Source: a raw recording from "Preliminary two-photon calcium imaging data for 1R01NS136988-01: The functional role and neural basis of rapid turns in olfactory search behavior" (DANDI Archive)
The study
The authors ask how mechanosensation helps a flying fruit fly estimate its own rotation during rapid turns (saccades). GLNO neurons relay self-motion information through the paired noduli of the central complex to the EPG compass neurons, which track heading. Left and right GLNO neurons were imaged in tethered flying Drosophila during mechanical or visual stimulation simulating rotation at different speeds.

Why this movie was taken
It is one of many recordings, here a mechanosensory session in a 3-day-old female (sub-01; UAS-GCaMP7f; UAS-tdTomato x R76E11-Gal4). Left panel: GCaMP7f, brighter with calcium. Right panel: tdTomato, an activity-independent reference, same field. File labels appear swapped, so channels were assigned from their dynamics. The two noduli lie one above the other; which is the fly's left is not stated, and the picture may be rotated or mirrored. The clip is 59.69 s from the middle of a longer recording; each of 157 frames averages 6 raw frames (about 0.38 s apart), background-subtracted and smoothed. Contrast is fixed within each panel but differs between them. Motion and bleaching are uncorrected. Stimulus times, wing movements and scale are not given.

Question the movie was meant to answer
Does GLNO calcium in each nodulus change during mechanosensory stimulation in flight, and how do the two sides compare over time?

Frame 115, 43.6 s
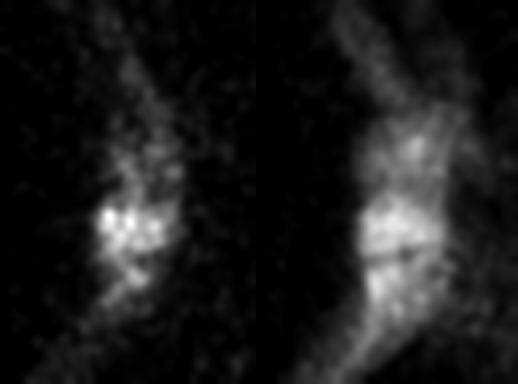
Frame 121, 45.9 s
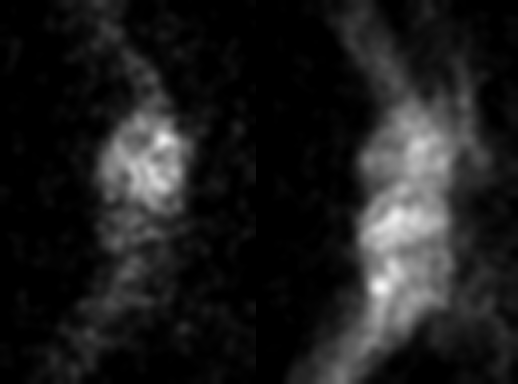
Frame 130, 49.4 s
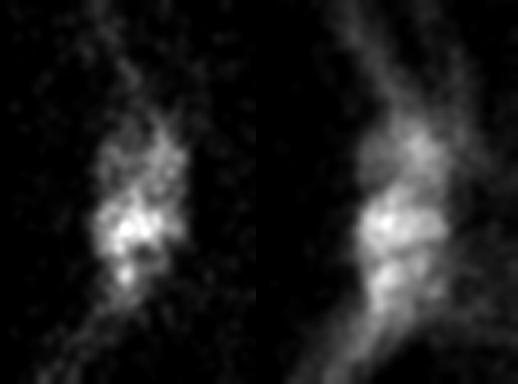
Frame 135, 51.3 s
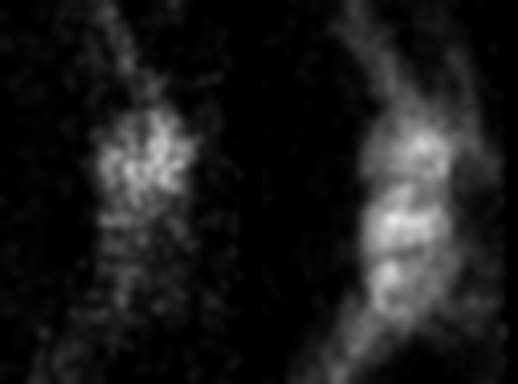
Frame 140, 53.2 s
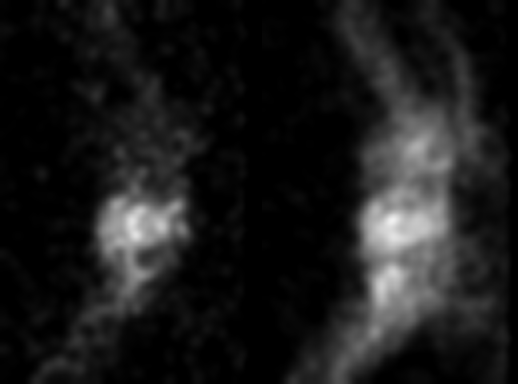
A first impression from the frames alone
Left and right GLNO populations ignite together from near silence. Seen: both noduli are weak and nearly balanced at 47.1-47.4 s, and both are strongly active by 48.2 s and still high at 49.0 s. Only then does the upper one fall while the lower stays bright. Because both sides start low, leftover calcium from a recent opposite turn cannot explain either rise. Earlier overlaps (35.6-37.5 s with a joint peak near 37.1 s, and 16.5-18.7 s) point the same way. Notes: both sides are high in about 15% of frames here, against 1-2% in four other flies of this dataset. Established: GLNO is treated as a source of side-specific self-motion signals, so a pure signed turn signal predicts opposition. Inference: a shared excitatory drive (flight state, airflow, forward speed, arousal or stimulus onset) may add to the signed one, so GLNO could carry more than rotation. Alternatives: turns alternating faster than 0.38 s averages and GCaMP7f can resolve, or an animal-specific tuning or imaging-plane difference. Movement exaggerates the rise slightly, since tdTomato also brightens.

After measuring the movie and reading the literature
Left and right turn-signal cells brighten together
In 1 of 6 flying fruit flies, the two populations of brain cells thought to report left and right turns were often bright together and once brightened within the same 0.38-second averaged frame, but this movie cannot show whether they were truly active together or in quick alternation.

The tests that would decide the cause, unaveraged 15.7 Hz frames aligned to wingstroke and stimulus times, cannot be run here. What follows is one event in one fly of six.

GLNO neurons feed the PEN cells that help turn the fly's compass (PMC9477501), so a signed turn signal should make left and right noduli alternate. In 5 of 5 other flies they mostly do: r = -.58 to -.81, both sides above half-range in 0.6-3.2% of frames. In the main fly r = -.22 and 14.6%, with bootstrap intervals that do not overlap the others'.

The joint rise is seen. Between frames 125 and 126 the upper nodulus goes from .36 to .66 and the lower from .28 to .92; by 127 they are 1.01 and .83. This far exceeds noise and survives ROI, registration and normalisation choices. Crosstalk is excluded because each side can be dark while the other is bright. Movement adds to it (tdTomato up about 25%). "Near silence" is overstated: upper signal was fading, and summed activity stood at the 21st-27th percentile. The lower axon barely rises at first.

The shared-drive meaning is untested. Overlap here is no greater than shifted traces give, and joint rises from low number 2 against 3.5 expected: weaker opposition, not synchrony. Averaging six raw frames could produce apparent joint rises, since calcium decays in .40-.45 s and this fly switches side most often (30 a minute against 14-23). Simulations with strictly exclusive drive reproduce its overlap and correlation. They less often produce its long joint run (5%, against 41% with shared episodes) or one-frame jump (16% against 47%). But shared episodes match the general statistics less often, so the overall advantage is only about 2- to 5-fold, on few runs and my own priors. I first took opposite swings inside the plateau as evidence for alternation; that depends on ROI (2-4 of 4 steps) and is absent in frames 94-99 (2 of 5), so I withdraw it.

My reading: some true co-activity in this fly is somewhat more likely (58%) than pure fast alternation (32%). Co-activity need not mean a shared drive; overlapping turn tuning, known for P-EN cells (PMC5440168), would do, and the clip cannot separate them. An odd imaging plane or labelling remains possible.

The record reports nothing on this and links no paper, and no passage I read reports left and right GLNO rising together. What is left as new is a single-fly observation and a cheap test on existing raw data.

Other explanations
1. Strict alternation faster than the imaging, blurred by calcium and averaging. For: this fly switches side most, 30 per minute against 14-23; calcium tau .40-.45 s is as long as a frame; exclusive models reproduce the overlap and r. Against: they seldom give the long joint runs (5%) or all joint features together (0.75%), and the antiphase inside plateaus that would support it fails across ROIs. About 32%.

2. Overlapping turn tuning (within the best explanation). For: P-EN neurons have mirror-symmetric overlapping tuning, half-maximal near zero rotation (PMC5440168). Against: both sides are also low together in 7% of frames, and half-maximal tuning does not itself put both near 1. About 30%.

3. Shared drive such as flight onset, airflow or arousal (within the best explanation). For: joint one-frame rise from lowish levels. Against: one event, one fly, no state record, no excess synchrony. About 28%.

4. Movement or focus. For: tdTomato brightens about 25% and a 1 px edge appears in frames 126-128. Against: GCaMP rises 1.8- and 2.7-fold and survives normalisation. Contributes; sole cause about 3%.

5. Different imaging plane or extra labelled cells in this fly. Clean single-side states argue against mixing; untested otherwise. About 7%.

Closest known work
Nearest: PMC5440168 (opened, passages): P-EN neurons imaged in left and right noduli of walking flies; activity flip-flops with turns, largely indifferent to forward speed; recorded tuning is mirror-symmetric but overlapping. Same structure and opposition. Differs: P-EN not GLNO, walking not flight. Left as new: one fly with weakly opposed GLNO calcium and one joint rise in flight.

PMC9477501 (opened, passages): connectome; GLNO inputs PEN neurons; LNO types could carry combinations of sensory and motor signals. Prediction, no GLNO physiology.

PMC7793622 (opened, passages): LNa neurons to noduli carry directional airflow signals; one side imaged. Different input neuron.

PMC10705278 (opened, passages): LNOa and PFNa nodulus calcium tuned to airflow direction. Different cells.

PMC10175609 (opened, passages): locust; some central-complex cells respond to optic flow whatever its type and direction; TN neurons, equivalent to GLNO, proposed as asymmetric turn inputs. No paired-nodulus imaging.

No passage read reports left and right GLNO rising together.

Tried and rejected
Crosstalk: rejected. ROI choice, registration or tdTomato division as cause: rejected. Saturation: 0.04% of pixels at the limit; no repeated frames. Photon noise .02-.03. Leftover calcium as cause of the rise: rejected, since both sides increase. Excess synchrony over shifted traces: tested, not found. Frame-by-frame antiphase as proof of alternation: tested across ROIs, withdrawn. A no-pause alternation model that gave r of -.62 or lower was superseded by models with pauses. Not testable here: raw 15.7 Hz frames, wingstroke and stimulus alignment.

